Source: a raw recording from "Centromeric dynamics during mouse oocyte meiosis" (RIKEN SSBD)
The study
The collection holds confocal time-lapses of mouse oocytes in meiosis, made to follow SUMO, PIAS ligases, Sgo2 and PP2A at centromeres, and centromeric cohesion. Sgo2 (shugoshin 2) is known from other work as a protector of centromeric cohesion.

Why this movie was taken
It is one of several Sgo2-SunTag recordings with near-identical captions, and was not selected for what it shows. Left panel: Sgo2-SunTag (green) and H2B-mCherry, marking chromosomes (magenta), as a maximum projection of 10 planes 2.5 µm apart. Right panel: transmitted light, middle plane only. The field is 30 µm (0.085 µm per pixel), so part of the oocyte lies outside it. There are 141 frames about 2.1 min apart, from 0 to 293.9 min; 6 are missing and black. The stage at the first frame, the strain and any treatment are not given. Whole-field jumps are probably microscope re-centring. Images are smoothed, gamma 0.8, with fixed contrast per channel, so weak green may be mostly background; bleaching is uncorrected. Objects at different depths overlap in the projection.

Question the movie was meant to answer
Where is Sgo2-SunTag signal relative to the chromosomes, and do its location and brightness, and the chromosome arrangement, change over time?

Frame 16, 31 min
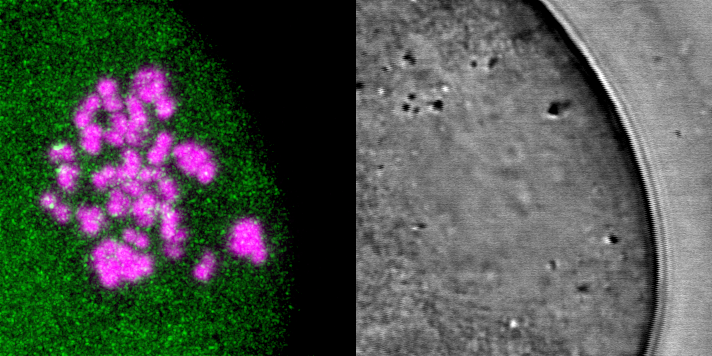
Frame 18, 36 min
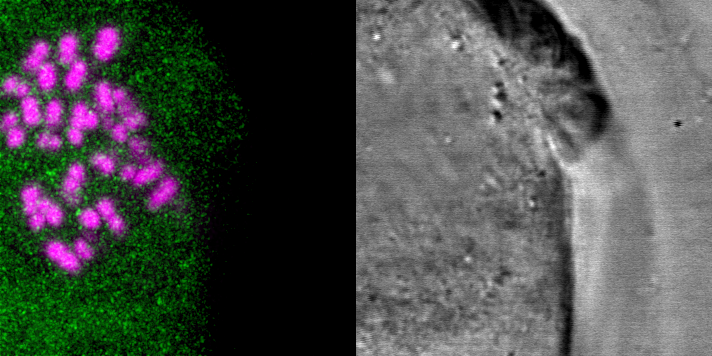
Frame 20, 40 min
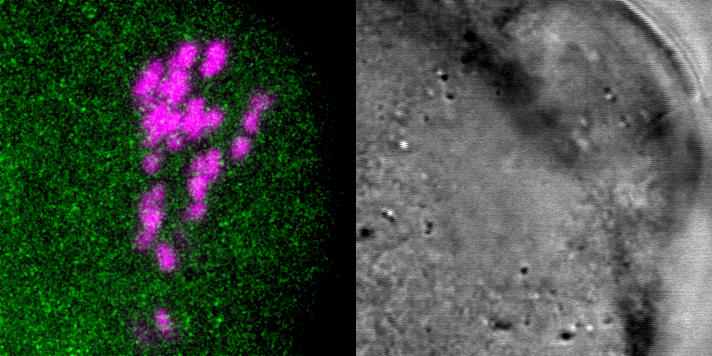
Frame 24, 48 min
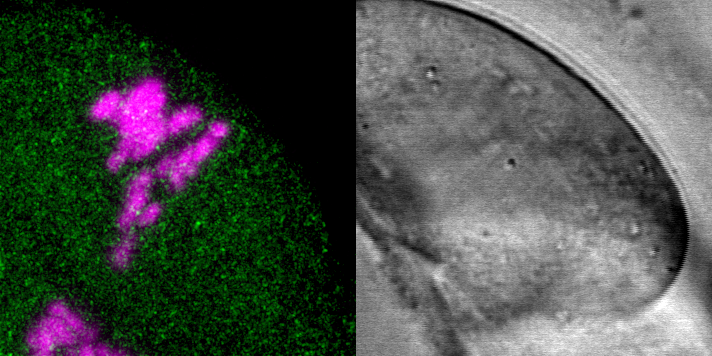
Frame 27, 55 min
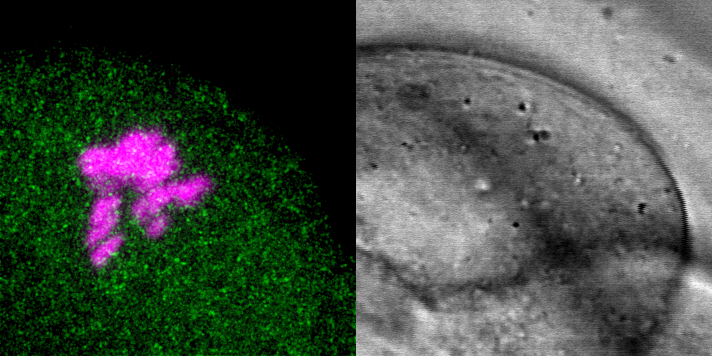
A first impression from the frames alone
Chromosomal Sgo2-SunTag disappears for about 75-80 min between divisions and returns before the chromosomes disperse. Seen: spots at chromosome edges are clear to about 29 min, sparse at 34-38 min, and absent from well-separated rods at 40-48 min. The packed mass at 67-109 min carries only specks like those in the cytoplasm. Spots then reappear from 115-122 min and are clear at 126 min, while the mass is still dense. Bare separated rods at 40-48 min argue against crowding as the cause of the loss. Spots returning in a still-packed mass argue against simple unmasking. Cytoplasmic signal is roughly level, so bleaching does not predict a return. Established: Sgo2 loss in late anaphase I and reaccumulation in meiosis II are reported in mouse oocytes, so the cycle itself is not new. Inference: Sgo2 recruitment comes before the chromosomes spread, so spreading on a spindle may not be needed to start it.

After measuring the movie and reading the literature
Cohesion guardian Sgo2 vanishes, then returns between divisions
In all four mouse egg cells examined, dots of the chromosome-cohesion protector Sgo2 fell below detection around the first chromosome separation, and in the three filmed long enough they reappeared about 80 to 90 minutes later as the packed chromosomes loosened, a cycle already described in print.

First, what could not be tested: no movie labels kinetochores, microtubules or cell-cycle state, and raw z-stacks are not available. The cause of Sgo2 loss and return, and whether a spindle is needed, therefore stay open. The claim that Sgo2 returns while the mass is at its tightest came out against: 0 of 3 oocytes.

Sgo2 guards the cohesin that holds sister chromatids together through the first meiotic division. The first reader saw Sgo2-SunTag spots vanish after anaphase I and return in a packed mass.

The cycle itself is there: loss below detection in 4 of 4 oocytes and return in 3 of 3 filmed long enough. In L16, spots on chromosomes are 6.7 times denser than in cytoplasm before segregation, reach the cytoplasmic level by frame 18, show no pooled excess through frame 53, and are enriched again from frames 54-60, at about 111-124 min. Separated rods at frames 20-25 carry no pooled excess, so crowding did not cause the loss, and bleaching cannot cause a return. Single frames in the gap (19, 24, 29, 32) do show small excesses.

Artificial spots of the earlier mean brightness are recovered almost fully in one test and only partly in another. Half-brightness spots are nearly missed in L16 and L21, so 'below detection' is the correct wording. Projection and smoothing add to this floor.

L8 shows the loss most cleanly, over about four frames around segregation. In L21 spot contrast was already falling before segregation. L17 and L21 show the return. Segregation to return takes about 80-90 min in all three.

Return precedes wide dispersal in 3 of 3, but the projected hull had already grown by about 20-40% (L16), 35-45% (L17) and 75% (L21), where a loosened mass at frames 96-99 still lacked spots. Loosening starts first or together with return. The hull also changes when the mass turns.

The tracked chromosomes in L16 lie over the extruding lobe at frames 21-25 and may belong to the polar body; I could not measure the compartment reliably.

The best explanation is known shugoshin cycling. PMC12436617 states that most endogenous oocyte Sgo2 is displaced at meiosis I exit and recruited again towards metaphase II; PMC2652116 reports loss and reloading in spermatocytes. The likely source, Ding et al. 2018, could not be read, so its coverage is inferred. What remains new is small: a similar delay despite differing loosening, in three oocytes, a weak lead for cell-cycle timing.

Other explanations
(1) Crowding or masking: unlikely as cause of the loss (0.05), since spots are missing from separated rods (L16 frames 20-25, L8 119-122). As a contribution to the apparent time of return it is not excluded, because loosening precedes or accompanies return in 3 of 3. Adding spots to a projection does not model optical screening.
(2) Bleaching, focus or depth: bleaching cannot give a return in 3 of 3; L8 loses spots within about four frames on in-focus chromosomes (0.03). Depth changes after re-centring may lower sensitivity in part of the gap (cytoplasm falls about a third in L16).
(3) Dimming below detection rather than full displacement: not excluded; up to about half of each spot's brightness could remain unseen in L16 and L21.
(4) Polar-body set: in L16 the tracked chromosomes overlie the extruding lobe at frames 21-25, so they may be in the polar body or in one half of an unusually equal division. Unresolved; it changes whose return this is, not whether it occurs.
(5) Projection and processing: a maximum projection of planes 2.5 µm apart, smoothed, gamma 0.8, can hide weak spots and merge neighbours, and rotation of the mass changes the hull. It could make the gap look emptier and shift the hull at return, but does not predict loss then return in 3 of 3.
(6) SunTag reporter behaviour: not testable here.

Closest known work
Nearest: PMC12436617 (opened) states that most endogenous Sgo2 is displaced from pericentromeric chromatin at meiosis I exit, then recruited again at high levels towards metaphase II in oocytes, citing Gryaznova 2021, Mengoli 2021 and others, and raises an undetectable residual pool or the SUMO pathway of Ding 2018. Same: the whole cycle. Left over: only the minute-scale delay and its order against chromosome loosening, in three oocytes; not found in the passages read.
PMC2652116 (opened): in male mouse meiosis SGOL2 disappears at the telophase I/early interkinesis transition and is reloaded during interkinesis, after Aurora B. Same: loss and reloading before prometaphase II. Differs: fixed spermatocytes with an interkinesis nucleus.
PMC8013787 (opened): Sgol2 between kinetochores at metaphase II, persisting at anaphase II onset; passages read do not cover the I-II gap.
PMC5612927 (opened): Sgo2 localisation in meiosis I requires Mps1 and Bub1; no gap timing in passages read.
PMC8629431 (opened): cohesin deprotection after meiosis I; no Sgo2 timing in passages read.

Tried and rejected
Shifted-mask null failed before frame 20 of L16 because the spread chromosomes fill the field; in-frame cytoplasmic density was used instead. Circle fits to the cell edge to tell oocyte from polar body gave inconsistent radii, 3 to 26 µm, with residuals up to 13 px, so no size claim is made. Mean green on chromosomes over cytoplasm falls from about 1.4 to about 1.0 and rises only to 1.1-1.2, a weaker readout than spots. Spot injection showed half-brightness spots nearly invisible in L16 and L21, so 'absent' was weakened to 'below detection'. Not run: a threshold sweep of the return frame. Cannot be run here: z-stack measurement, and any kinetochore, tubulin or cell-cycle test.

